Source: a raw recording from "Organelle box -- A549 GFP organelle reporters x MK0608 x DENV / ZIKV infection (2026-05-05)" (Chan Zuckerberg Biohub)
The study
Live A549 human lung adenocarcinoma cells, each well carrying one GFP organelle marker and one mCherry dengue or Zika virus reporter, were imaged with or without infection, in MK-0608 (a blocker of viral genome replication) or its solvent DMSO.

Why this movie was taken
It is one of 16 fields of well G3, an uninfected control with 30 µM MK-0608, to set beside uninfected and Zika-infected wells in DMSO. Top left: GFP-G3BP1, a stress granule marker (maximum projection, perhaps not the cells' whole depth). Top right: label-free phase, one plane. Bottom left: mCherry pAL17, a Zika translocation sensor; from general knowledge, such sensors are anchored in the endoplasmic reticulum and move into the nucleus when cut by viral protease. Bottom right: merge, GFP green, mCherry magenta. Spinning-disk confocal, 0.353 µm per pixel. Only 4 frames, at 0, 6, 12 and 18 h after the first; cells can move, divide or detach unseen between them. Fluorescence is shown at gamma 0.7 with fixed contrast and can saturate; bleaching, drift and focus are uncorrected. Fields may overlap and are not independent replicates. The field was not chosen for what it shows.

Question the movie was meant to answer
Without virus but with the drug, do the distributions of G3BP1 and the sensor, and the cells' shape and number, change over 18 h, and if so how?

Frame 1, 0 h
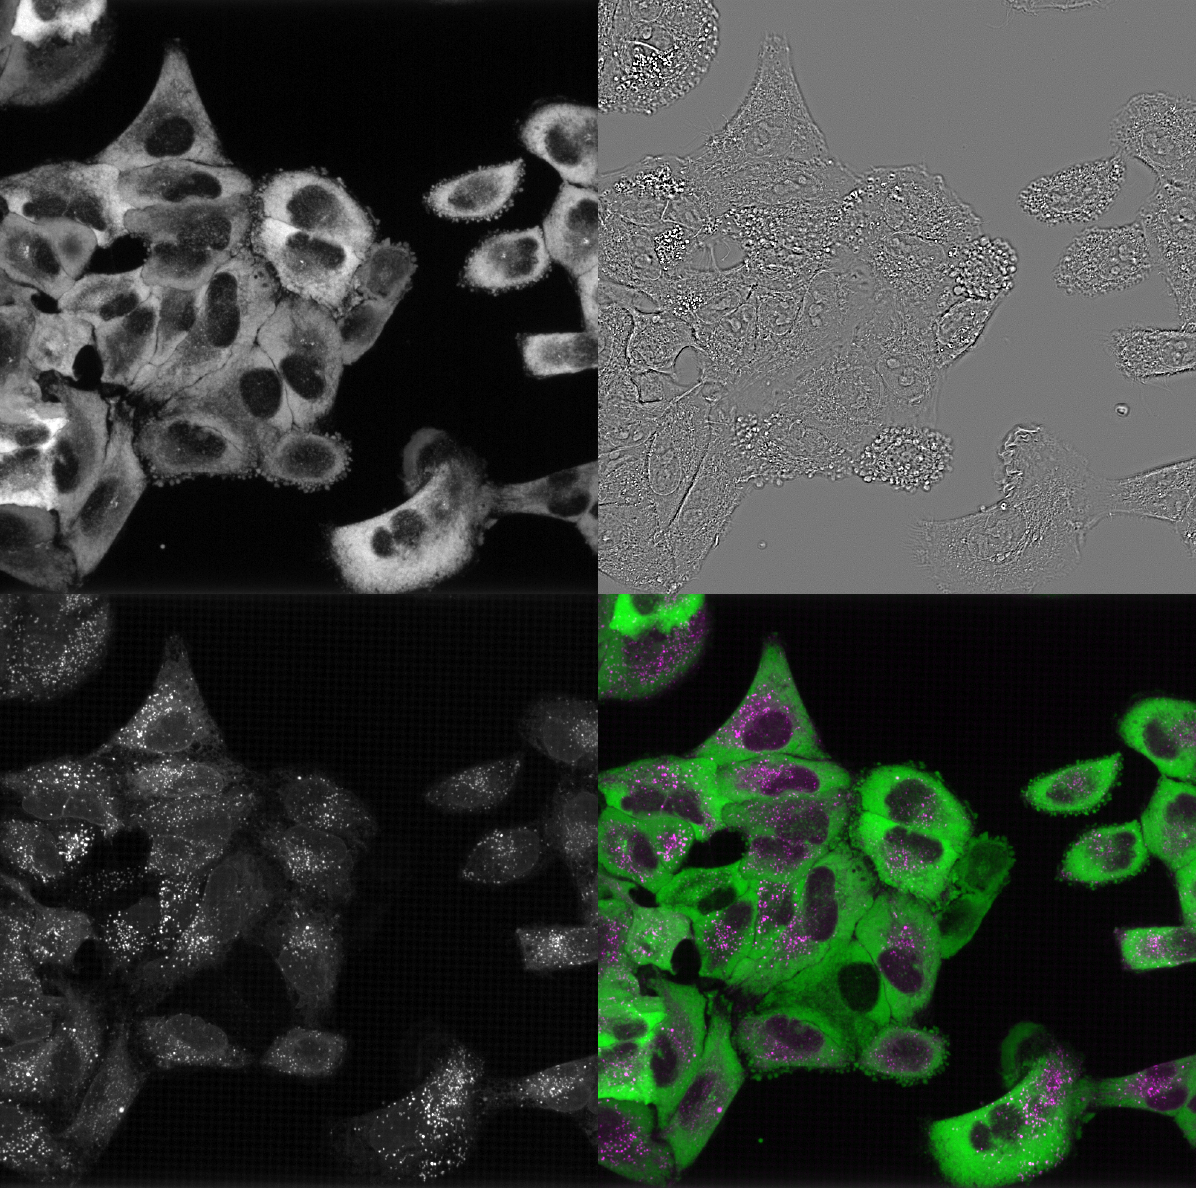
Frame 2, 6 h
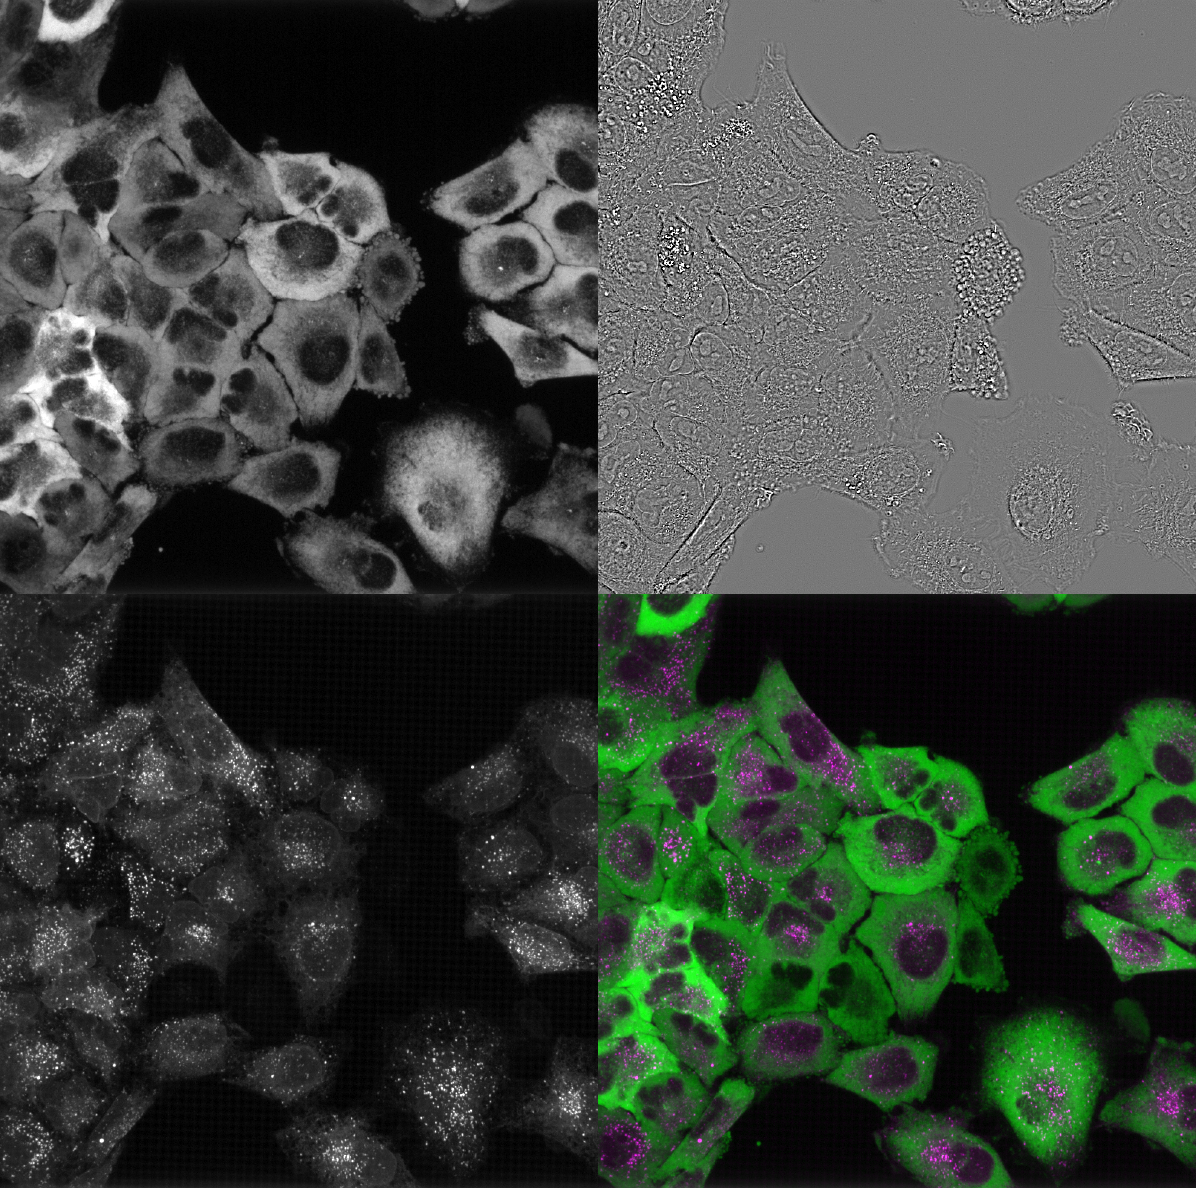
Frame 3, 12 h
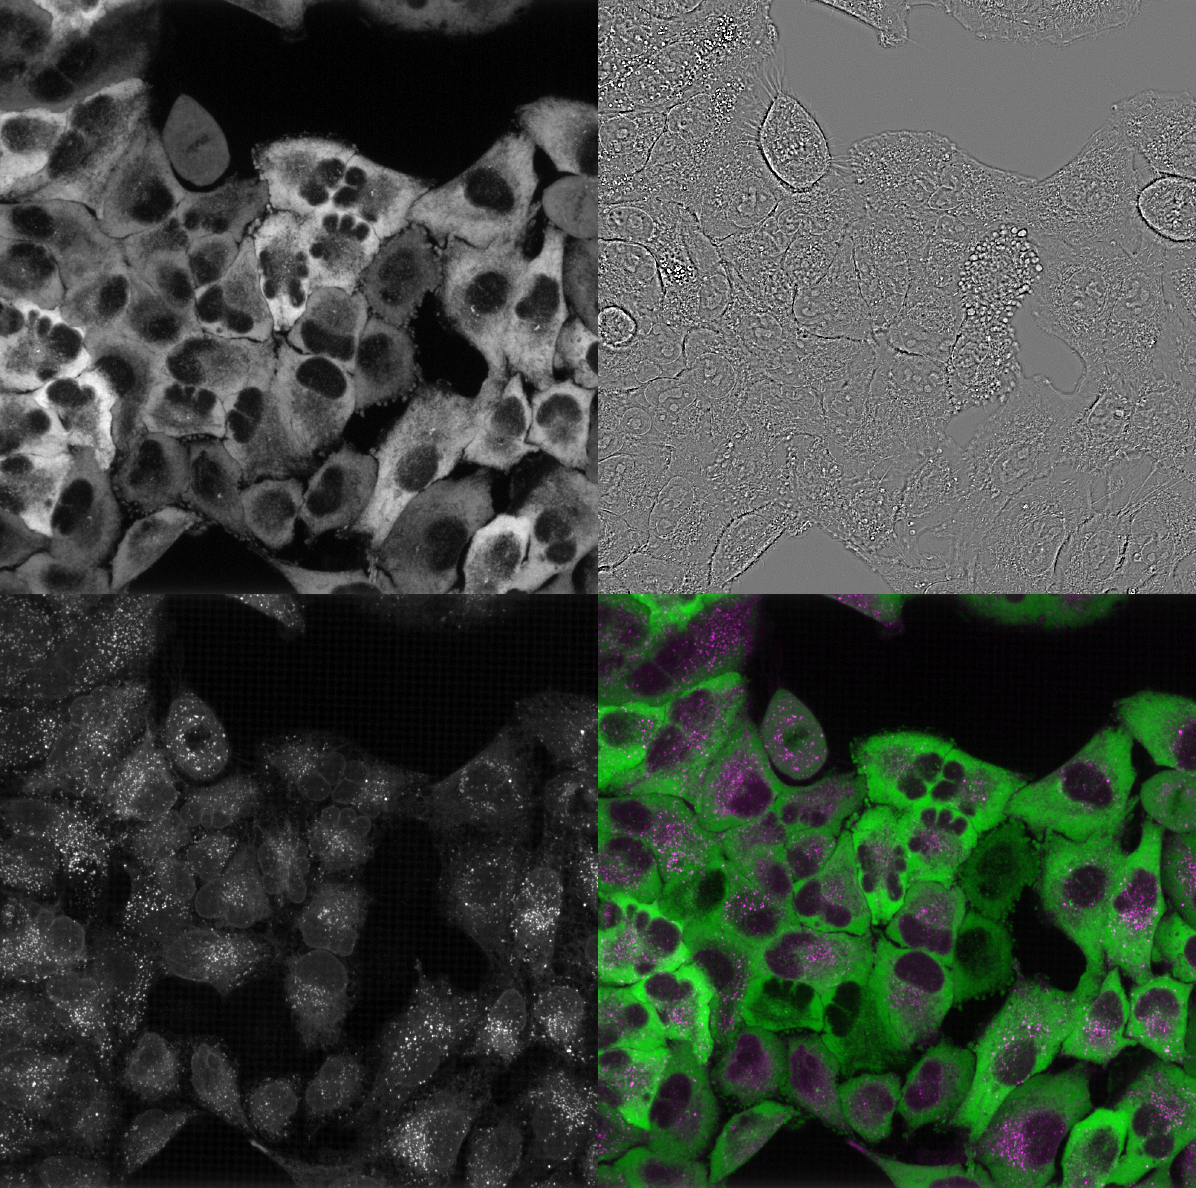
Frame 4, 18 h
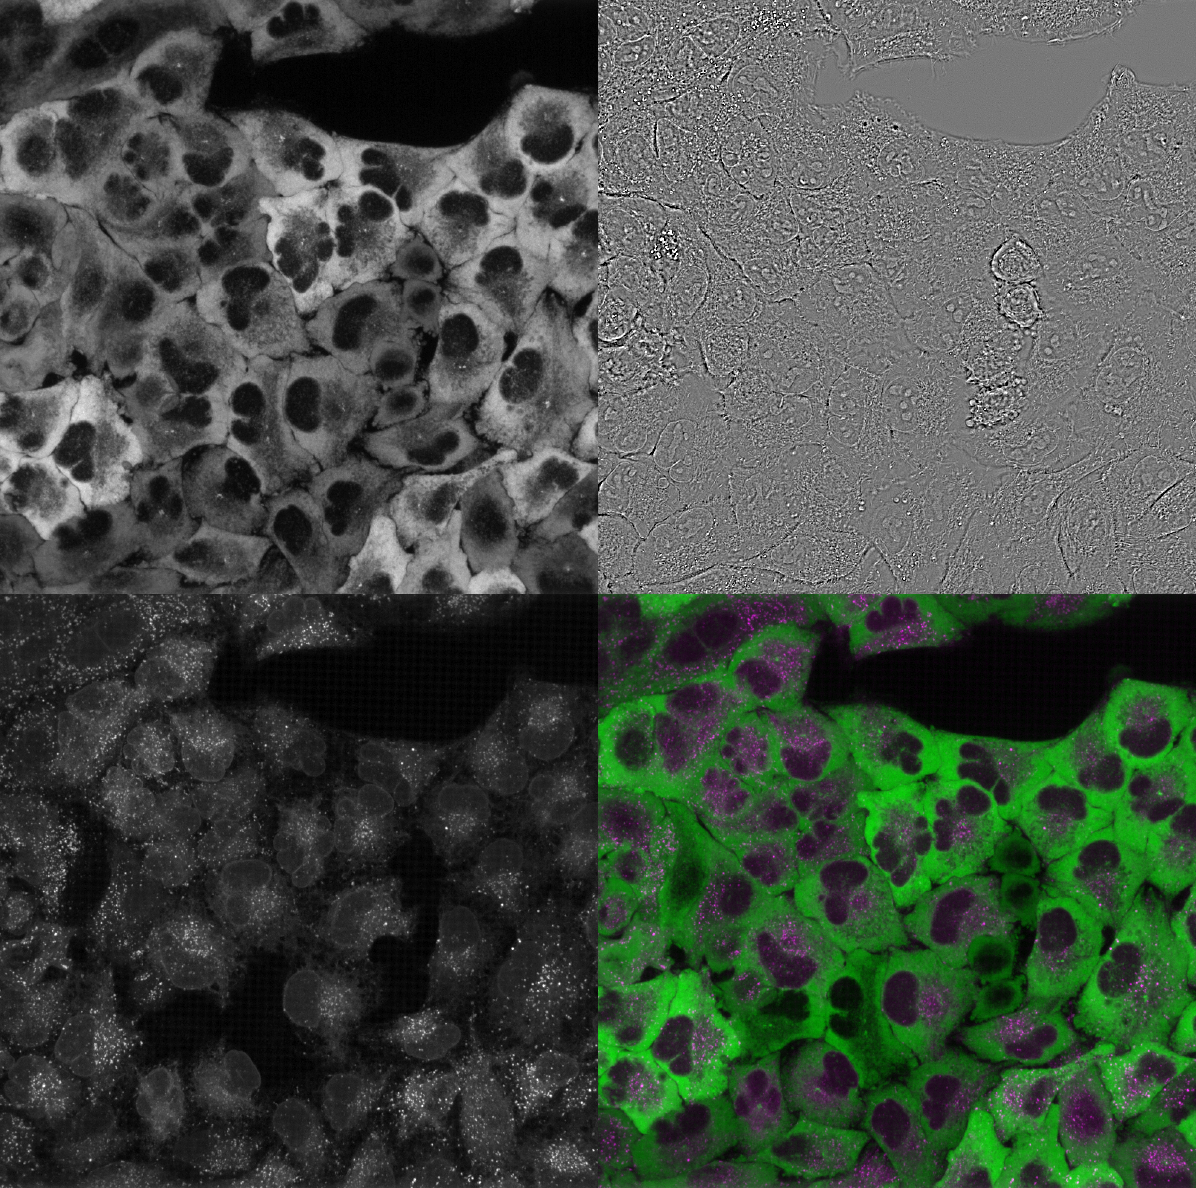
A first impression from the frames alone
Nuclear lobulation persists and increases as the sheet fills, instead of resolving after mitosis. Frames: lobed nuclei at 6 h have not disappeared by 12 h, and by 18 h kidney-shaped, bilobed or multilobed nuclei are common among cells that had mostly oval nuclei. Known: newly formed nuclei normally round up within a few hours of mitosis. Inference: either every division leaves lasting lobes, or nuclei that have not divided are being deformed by crowding or cytoskeletal pulling. Six-hour gaps hide which. Similar nuclei in uninfected DMSO fields make a drug-only cause unlikely, but repeated illumination, reporter load or the A549 line itself remain open.

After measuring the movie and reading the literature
Dividing lung cancer cells often keep lobed nuclei
In uninfected lung cancer cells, 8 of 13 hand-followed divisions gave two daughters with nuclei split into lobes, often lasting 6 to 12 hours or more, but the other divisions did not, the cause is untested, and the same lobing is common without the drug.

The cause of the lobes could not be tested: there is no DNA, lamin or tubulin marker, nothing between 6 h frames and no unimaged well. What is secure is the shape. G3BP1-GFP is excluded from nuclei, and many outlines are split into two to six rounded lobes around a clear perinuclear zone. Because GFP is a maximum projection, I checked the sensor channel: in bright cells, thin rims follow the individual lobes, so most are not vacuoles or overlap, although some binucleate cells were counted as lobed.

In shuffled tiles scored by eye, lobed nuclei in the main field rose from 4/29 at 0 h to 19/48 at 18 h (p = 0.021, uncorrected). The other four counted fields point the same way but none is significant, and one DMSO field is flat (10/31 to 14/41). Lobed nuclei are already common in DMSO at the first frame (23/66, against 9/78 in drug fields), so the drug is not needed. They also appear in the one Zika field opened.

The first reader's two readings were lasting lobes after every division, or crowding. Neither holds as stated. Among 13 hand-picked divisions, both daughters were lobed in 8. The clearest is a stacked pair: the upper cell divided first to lobed daughters while the undivided lower nucleus was smooth at 6 h; that cell then gave two multilobed daughters, and all four remain lobed at 18 h. A DMSO pair gave four lobed daughters that were still lobed 6 h later, beside an undivided nucleus that stayed round for 18 h. But 5 divisions did not give two lobed daughters. A DMSO nucleus in several pieces gave nearly smooth daughters, one lobed daughter became oval, and 1 of 7 undivided cells gained deep lobes. Crowding found little support: at fixed time, lobing does not follow local cell number or coverage, but 20 tiles cannot exclude a weak effect.

My reading, about 60%, is a high baseline of lobing in this A549 reporter population, often first seen after division and lasting hours. That lobes form at mitotic exit, and that microtubules make them, is inference. Imaging stress may add to the increase but cannot explain the first frame.

The record has no paper and says nothing of nuclear shape. The nearest result I opened is lobed daughters in KIF22 mutants, 64-68% of divisions against 6% in controls; YB-1 loss, TPX2 excess and mitotic slippage are similar. What is left is a new case in A549 cells without such a perturbation.

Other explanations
Crowding as main cause (about 15%). For: coverage in the main field rises from 0.49 to 0.81 with lobing; late tiles have more lobes. Against: at fixed time lobing does not follow cell number or coverage (rho -0.01 and 0.06 at 0 h; 0.04 and -0.11 at 18 h; 20 tiles each); at matched coverage 0.6-0.85, 5/39 at 0 h vs 55/150 at 18 h, but only 4 early tiles; at coverage near 0.48, DMSO G2_0 has 32% and main 14%. Low tile numbers cannot exclude a weak effect.
Interphase cytoskeletal pulling on soft nuclei (about 40% as contributor, compatible with the above). For: 1 of 7 undivided cells gained lobes; lobes cup the hub. Against: no marker, no perturbation.
MK-0608 as sole cause (under 5%). Against: DMSO has more lobed nuclei at 0 h (23/66 vs 9/78) and 18 h (37/89 vs 37/120). One well per condition, so no drug effect in either direction can be claimed.
Imaging stress (about 10% for the increase). Cannot explain lobes in the first frame; no unimaged well.
Sampling (about 15% for the increase): one scorer, 1 of 5 fields significant, sisters counted as independent.
Reporter load or line: cannot be tested, all cells carry reporters.
Projection, overlap or vacuoles (about 5% for the lobes as a whole): rims in a second channel follow the lobes, but binucleate and overlapped cells inflate the counts.

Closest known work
Nearest: PMC9302971 (opened, passages). KIF22 mutants in HeLa give lobed and fragmented daughter nuclei in 64-68% of live divisions vs 6% in control cells. Same: lobes follow division and such nuclei retain nuclear protein. Differs: mutant transgene, HeLa, DNA label. Left as new: lobed daughters, lasting 6-12 h, in A549 reporter cells with no mitotic perturbation, in drug and DMSO wells.
PMC4350100 (opened, passages): YB-1 knockdown gives G1 lobulated nuclei, reduced by low nocodazole; says lobulated nuclei already occur in some cancer cells. Differs: knockdown, HeLa.
PMC7072206 (opened, passages): excess TPX2 in RPE-1 gives doughnut nuclei around the centrosome from telophase into interphase. Differs: overexpression, rings.
PMC13672370 (opened, passages): mitotic slippage gives soft nuclei deformed by microtubules and still deformed in the next G2; normal RPE-1 divisions preserve shape. Differs: here cells split in two.
PMC13650492 (opened, passages): nuclear wrinkles increase with density in MCF10A. Differs: fine folds; density not supported here.
PMC8534263 (opened, passages): in MDCK, lobulated nuclei go with loss of ZO-2 or contacts, opposite to crowding.
PMC11647624 (not opened, abstract opening): vimentin at nuclear concavities in MDA-MB-231.

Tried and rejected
Automatic segmentation: failed visual check, no numbers used. Density as driver: near-zero tile correlations. Drug-only cause: rejected by DMSO fields. Focus and bleaching: sharpness nearly constant, small GFP decline. Vacuoles or overlap for all lobes: mCherry rims follow lobes. 'Every division leaves lasting lobes': rejected, 5 of 13 did not. 'Only crowding': rejected as sole cause. Bottom-edge main lineages were too uncertain to count.

